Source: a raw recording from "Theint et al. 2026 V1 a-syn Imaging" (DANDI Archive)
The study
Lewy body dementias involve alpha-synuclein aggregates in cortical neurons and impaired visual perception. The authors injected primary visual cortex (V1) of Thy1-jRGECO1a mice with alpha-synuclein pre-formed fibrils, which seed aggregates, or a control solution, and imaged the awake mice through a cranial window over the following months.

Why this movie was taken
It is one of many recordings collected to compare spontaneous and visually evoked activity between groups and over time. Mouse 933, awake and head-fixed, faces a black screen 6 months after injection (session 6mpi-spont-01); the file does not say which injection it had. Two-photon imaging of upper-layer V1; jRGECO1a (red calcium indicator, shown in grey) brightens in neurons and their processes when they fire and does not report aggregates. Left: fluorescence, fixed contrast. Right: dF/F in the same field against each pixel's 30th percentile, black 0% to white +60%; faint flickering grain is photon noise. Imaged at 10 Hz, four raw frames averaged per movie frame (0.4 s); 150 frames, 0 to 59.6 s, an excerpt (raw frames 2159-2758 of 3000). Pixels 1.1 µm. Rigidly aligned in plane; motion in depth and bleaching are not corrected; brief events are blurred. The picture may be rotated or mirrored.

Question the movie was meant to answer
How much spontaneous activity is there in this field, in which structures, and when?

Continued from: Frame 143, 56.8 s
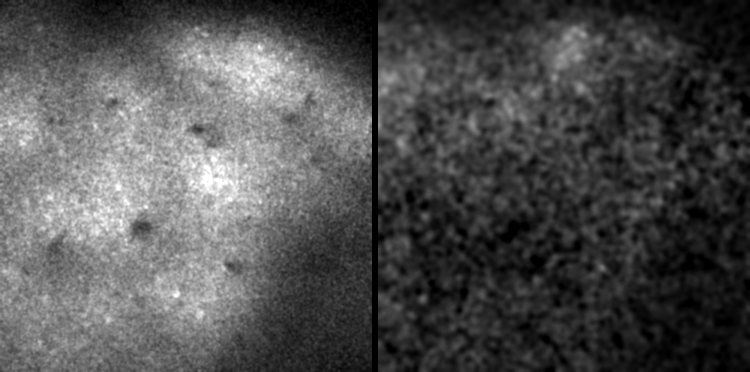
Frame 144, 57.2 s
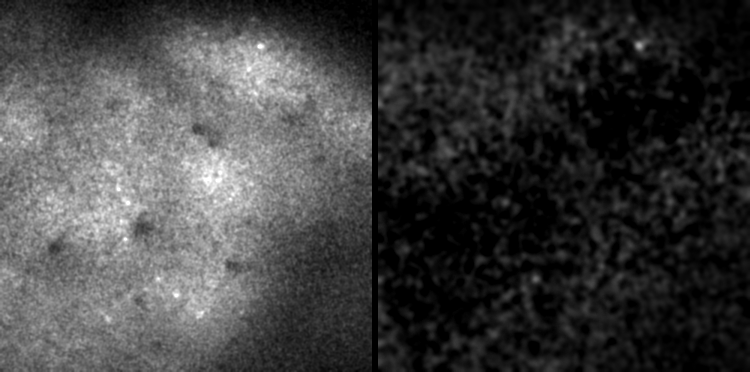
The neuropil loses most of the 56.8 s rebound within one 0.4 s step: about a quarter remains. That is within the range of jRGECO1a transients in this study and of its half-decay of 110 to 180 ms (PMC6181368), so calcium clearing after shared input is a fair reading, though a quick change of focus is not excluded. The fall is uneven: bright neuropil below the upper dim margin and the field around the central gaps return to baseline or below, while the upper field opposite the broad dim margin keeps about 12%, close to half its peak. The patch beside the upper margin nearly disappears. An uneven remainder could mean that input continues in one region, or that the tissue has tilted. Several bright puncta in the lower neuropil show little dF/F, so they report resting fluorescence only.

One punctum near the upper dim margin stands out in dF/F as its surroundings darken. It is the same bright structure that flared at 0.8 to 2.0, 4.4 to 5.2 and 40.4 to 42.8 s. Calcium entry into a process is possible, but a permanently bright structure returning to focus fits at least as well. No soma clearly fires.

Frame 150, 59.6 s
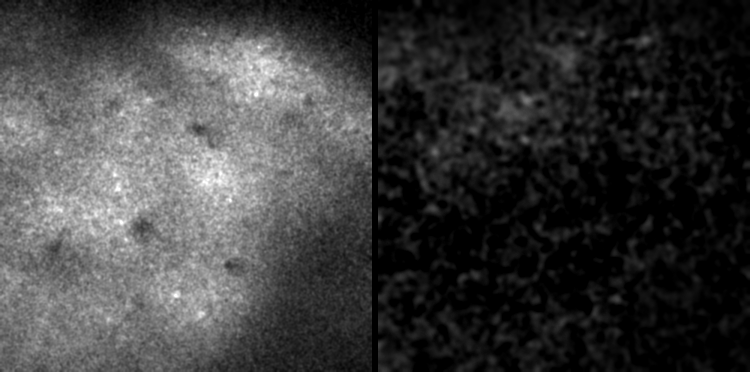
The neuropil ends the movie with one region still raised. Through 58.4 s a patch on the side toward the broad dim margin lies about 4% below baseline, while the upper region opposite stays 11 to 15% up. Signal then evens out by 58.8 s, is broad at 59.2 s, about 6%, and drops out of the lower field by 59.6 s, when the upper region still holds about 10%. That region has averaged about 10% over the last ten seconds, against nearly zero in the ten before, which is the longest-lasting change in this minute. Sustained input to dendrites and axons there is possible; a slow tilt or drift that brings brighter tissue into the plane beside the dim margin would look the same, and the excerpt ends before it resolves.

The 57.2 s punctum falls back by 57.6 s, while another near the upper margin flickers in one place, which could be repeated calcium entry or refocusing.

Across this minute no soma clearly fires. Spontaneous activity detectable here is at most weak, limited to broad neuropil rises of uncertain origin and a few candidate processes, and depth motion could hide more.

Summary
In awake V1, spikes and synaptic input raise calcium in neurons and their processes, brightening jRGECO1a, whose half-decay in V1 of Thy1 lines is only 110 to 180 ms (PMC6181368). Here labelled neuropil dominates, surrounding unlabelled gaps that are probably cell bodies or vessels, and no soma clearly fires. The neuropil alternates between broad rises of 6 to 12% (4.0, 7.6, 14.8, 28.8, 34.0, 40.0, 49.2, 56.8 s; strongest at 28.8 and 56.8 s) and lows (13.6, 34.8, 37.2, 45.6 s). From 50.4 s the upper field opposite the broad dim margin stays raised, by about 10% on average. Movement in depth is real: sets of puncta far apart come and go together and return together (9.2 and 29.2 s; 19.6, 26.0 and 46.0 s). About a third of the broad variation follows such shifts; the rest is unresolved. The rises at 7.6, 14.8, 28.8, 40.0 and 56.8 s fade at a rate jRGECO1a could follow, whereas those at 4.0, 34.0 and 49.2 s leave almost nothing 0.4 s later.

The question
The movie answers this only partly. Detectable spontaneous activity is weak and sparse: no firing soma in this minute. Another field of this mouse a month earlier and one from another mouse, shown on nearly the same scale, contain clear round transients, so the display would reveal them. The best local candidates, probably dendrite or axon segments, are a lower punctum at 14.8 to 17.2 s and an edge punctum at 30.4 to 30.8 s, the latter during a shift in focus; puncta at 40.8 and 46.4 s recur with focus and are weaker evidence. Broad rises, best at 28.8 and 56.8 s, may include shared input; none is proven. Motion could hide weak transients, so apparent quiet is not proof of silence. One mouse of unknown injection cannot show an effect of alpha-synuclein.

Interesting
1. The neuropil rises and falls over fractions of a second to seconds, often regionally. Axial shifts of several microns occur in awake mice (PMC7318612). Vessel dilation alone seems too small: apparent GFP changes in V1 at locomotion onset averaged about 1% (PMC12119086). I am confident that motion contributes, less of its share. Body tracking and a calcium-independent reference label would separate it from calcium.

2. Several puncta stay bright with little dF/F, including two in the lower neuropil that recur from 0.0 to 59.6 s. They could be lysosomes holding indicator, as shown for jRGECO1a with LAMP-1 (PMC4846379), lipofuscin or resting processes. Their brightness is clear; their identity is uncertain. Spectral imaging of unlabelled mice and lysosomal staining would test this.

3. Neuropil is bright, yet few somata are outlined and none clearly fires. The plane may lie in layer 1; Thy1-jRGECO1a lines label layer 5 more than layer 2/3 (PMC6181368), so much of the glow may be apical dendrites. Labelled cells may also be sparse or silent. Confidence is low. A depth stack, visual stimulation and histology would distinguish these, including neuronal loss.

